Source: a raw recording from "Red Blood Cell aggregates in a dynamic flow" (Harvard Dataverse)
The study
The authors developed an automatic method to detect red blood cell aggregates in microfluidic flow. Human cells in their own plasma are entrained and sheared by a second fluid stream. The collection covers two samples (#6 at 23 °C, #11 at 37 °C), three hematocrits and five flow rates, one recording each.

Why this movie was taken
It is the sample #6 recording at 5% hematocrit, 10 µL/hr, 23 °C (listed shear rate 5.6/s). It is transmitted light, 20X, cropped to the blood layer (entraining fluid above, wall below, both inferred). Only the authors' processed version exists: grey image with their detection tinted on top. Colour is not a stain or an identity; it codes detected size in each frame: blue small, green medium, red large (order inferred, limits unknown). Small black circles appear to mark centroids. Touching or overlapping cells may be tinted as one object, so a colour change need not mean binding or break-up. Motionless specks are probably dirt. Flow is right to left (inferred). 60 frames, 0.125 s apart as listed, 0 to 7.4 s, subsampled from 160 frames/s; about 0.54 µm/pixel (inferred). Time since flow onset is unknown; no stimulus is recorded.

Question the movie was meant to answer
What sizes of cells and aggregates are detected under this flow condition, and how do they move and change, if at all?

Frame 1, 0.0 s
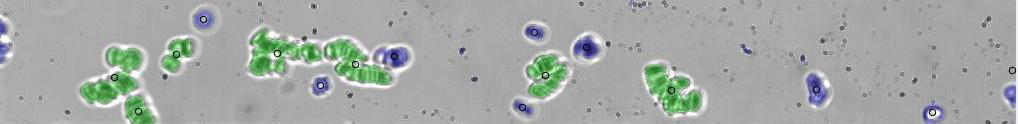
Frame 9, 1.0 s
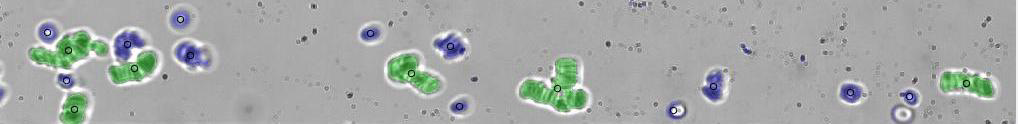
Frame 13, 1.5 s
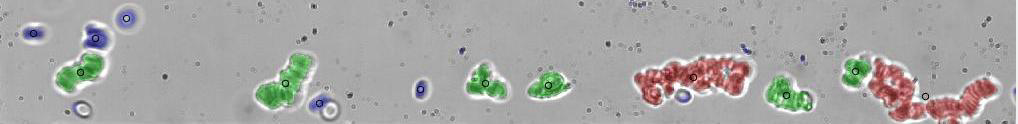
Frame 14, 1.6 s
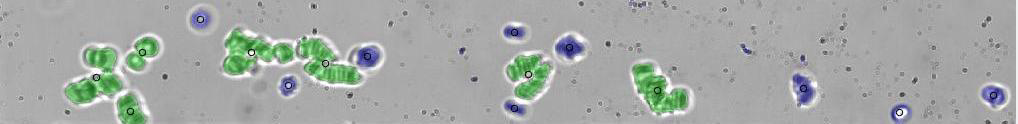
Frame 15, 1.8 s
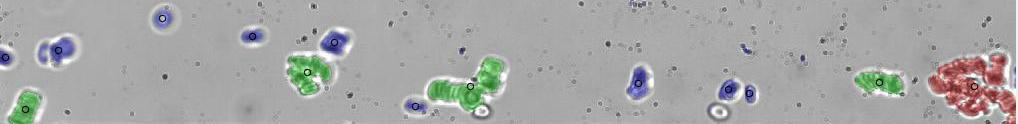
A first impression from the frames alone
Cells in separate lanes speed up in proportion, so the flow itself seems to accelerate during the recording. Seen (rough readings from the contact sheets): the slow cell goes from about 12 µm/s in the first 1.4 s to about 14 at 4-5 s and 17 at 6-7 s. The three-armed aggregate goes from about 60 to 65 to 72 µm/s between 0 and 4.6 s, and stays close to five times the slow cell's speed throughout. The wall cell rises from about 21 to 25 µm/s between 4 and 7.4 s, a similar fraction to the slow cell over that interval. The aggregate crosses most of the field while the two slow cells each move less than about 100 µm, so a change with time fits better than a change along the channel. Inference: drive or pump flow is drifting upward, so '10 µL/hr, 5.6/s' is not one steady condition here. This would also explain much of the four-lobed clump's smooth rise from about 80 to 120 µm/s, which the summary lists without a cause. Separations late in the movie may partly reflect stronger flow. Syringe pumps at very low rates are known to fluctuate over seconds.

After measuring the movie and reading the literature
Followed blood cells speed up; cause not settled
In a seven-second recording labelled as one constant flow, four cells or clumps singled out and followed all sped up, but the average speed at fixed places did not rise, so it is not settled whether the flow changed or the cells moved into faster layers.

The tests that went against the flow reading come first. If the whole flow had risen by about a third, objects passing a fixed place should be faster late. They are not: the time term is -0.06 log (CI -0.21 to 0.07), and -0.03 (-0.20 to 0.13) when object size is included. Only a change in the depths sampled could hide such a rise, and depth is not recorded. The fastest objects do not become faster either. Pump records, entraining-fluid velocity and the original sequence cannot be examined.

What is seen is still real. After duplicated, displaced and spliced frames were handled, 4 of 4 singled-out objects speed up. The slow round cell goes from 2.90 to 4.08 px/frame, the three-armed aggregate from 14.3 to about 17, and two wall cells by about 32% and 6%. The aggregate stays near five times the slow cell's speed. The slow cell's defocus ring is unchanged. Its rise is gradual across consecutive frames, so the export faults do not produce it; a growing frame interval is not excluded. The tint and cropping can shift centroids, but templates and the authors' circles agree, and the tracker reverses sign on the reversed movie.

In the rest of the field, pooled tracks gain 37%, an interval that counts several tracks on one clump. Grouping neighbours gives the fairer count: 4 of 7 groups speed up in the first two seconds, 4 of 6 in intermediate windows, and 5 of 5 in the last two. These groups and the slow cell do not take their largest steps at the same time. Acceleration is therefore shared late, but not shown to be proportional throughout.

In the two other sparse movies pooled tracks also accelerate. In the 7.5 µL/hr movie this fades in grouped counts and the lanes are unequal. Cells drift toward the entraining stream in all three, and speed is higher downstream in two of them, so migration into faster layers is a serious rival.

I put a late rise in drive at about 0.4 and migration at 0.35, with the rest divided between interface shift, time base and bias. Cause is untested in each case.

The nearest opened paper on cause, PMC10007838, documents unsteady syringe-pump flow. The nearest experiment, PMC6053157, names a syringe pump and considers only steady flow. What remains new is a caveat on one nominal condition. The linked paper could not be read.

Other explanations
1. Cells move into faster layers (lift from floor or wall, drift toward the entraining stream); about 0.35. For: no rise at fixed positions; higher speed downstream in the main movie (0.26 log per 1000 px, CI 0.06-0.46) and the 7.5 movie (0.30, 0.15-0.45), but not the 20 movie (-0.14, -0.51 to 0.22); upward drift, greater in upper lanes (dy/dx 0.033, 0.019, 0.014, 0.001); 7.5 movie near-wall +42% against +2% above y 70. Against: does not predict late timing; late ratios uncorrelated with dy (0.02, n = 19); slow cell's ring unchanged.

2. Shift of flow ratio or interface between the two streams; about 0.12. Could accelerate lanes unequally and alter which objects pass. Untested.

3. Time base drift or lost frames; about 0.08. Misplaced frames show a buffering or export fault. It would scale all lanes, so the fixed-position result counts against it too. No clock in the image.

4. Tracking bias; about 0.05. Time reversal flips the sign and circles agree with templates, so unlikely for the named objects. Choosing late windows after looking remains.

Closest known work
PMC10007838 (opened, passages; nearest for the proposed cause): syringe-pump uncertainty 8-20 times that of pressure-driven flow, motor and lead-screw oscillation, slow response. Same proposed cause; much faster flow, no blood cells or aggregates.
PMC6053157 (opened, passages; nearest experiment): same setup family, assumes steady flow, averages over time.
PMC7231304 (opened, passages): syringe-pump flow unstable at small rates from stepper vibration; different device.
PMC4545193 (tried, not in the open collection).
PMC7281095 (not opened, search opening only): air compliance and syringe instability in blood microfluidics.
Left as new: only that objects in this nominally steady recording change speed within seconds, a quality caveat.

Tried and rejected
- My earlier counts of tracks (17 of 19 late) treated several tracks on one clump as independent; replaced by groups. Grouping is coarse and may merge true neighbours, so 5 is a low count.
- My earlier remark that the 7.5 movie's plateau matches its slow cell is withdrawn as evidence: grouped counts show no shared rise there.
- Median and 97th percentile speed against time: flat medians (18.2, 18.1, 17.1, 17.9, 18.2).
- Time and position fitted together within tracks: collinear, unstable (+101% in the 7.5 movie).
- Acceleration against speed: inconclusive in the main movie (intercept 0.53%/frame, CI -0.5 to 1.39); in the 7.5 movie slower tracks accelerate more, against proportional acceleration.
- First centroid linking: confused by touching cells.
- By-eye slowing in the 20 µL/hr movie: compared different cells.
- Camera tilt: drift differs by lane, and the wall edge in the 20 movie is nearly level, so tilt alone does not fit.
- Dense or fast movies: coarse patch speeds only.

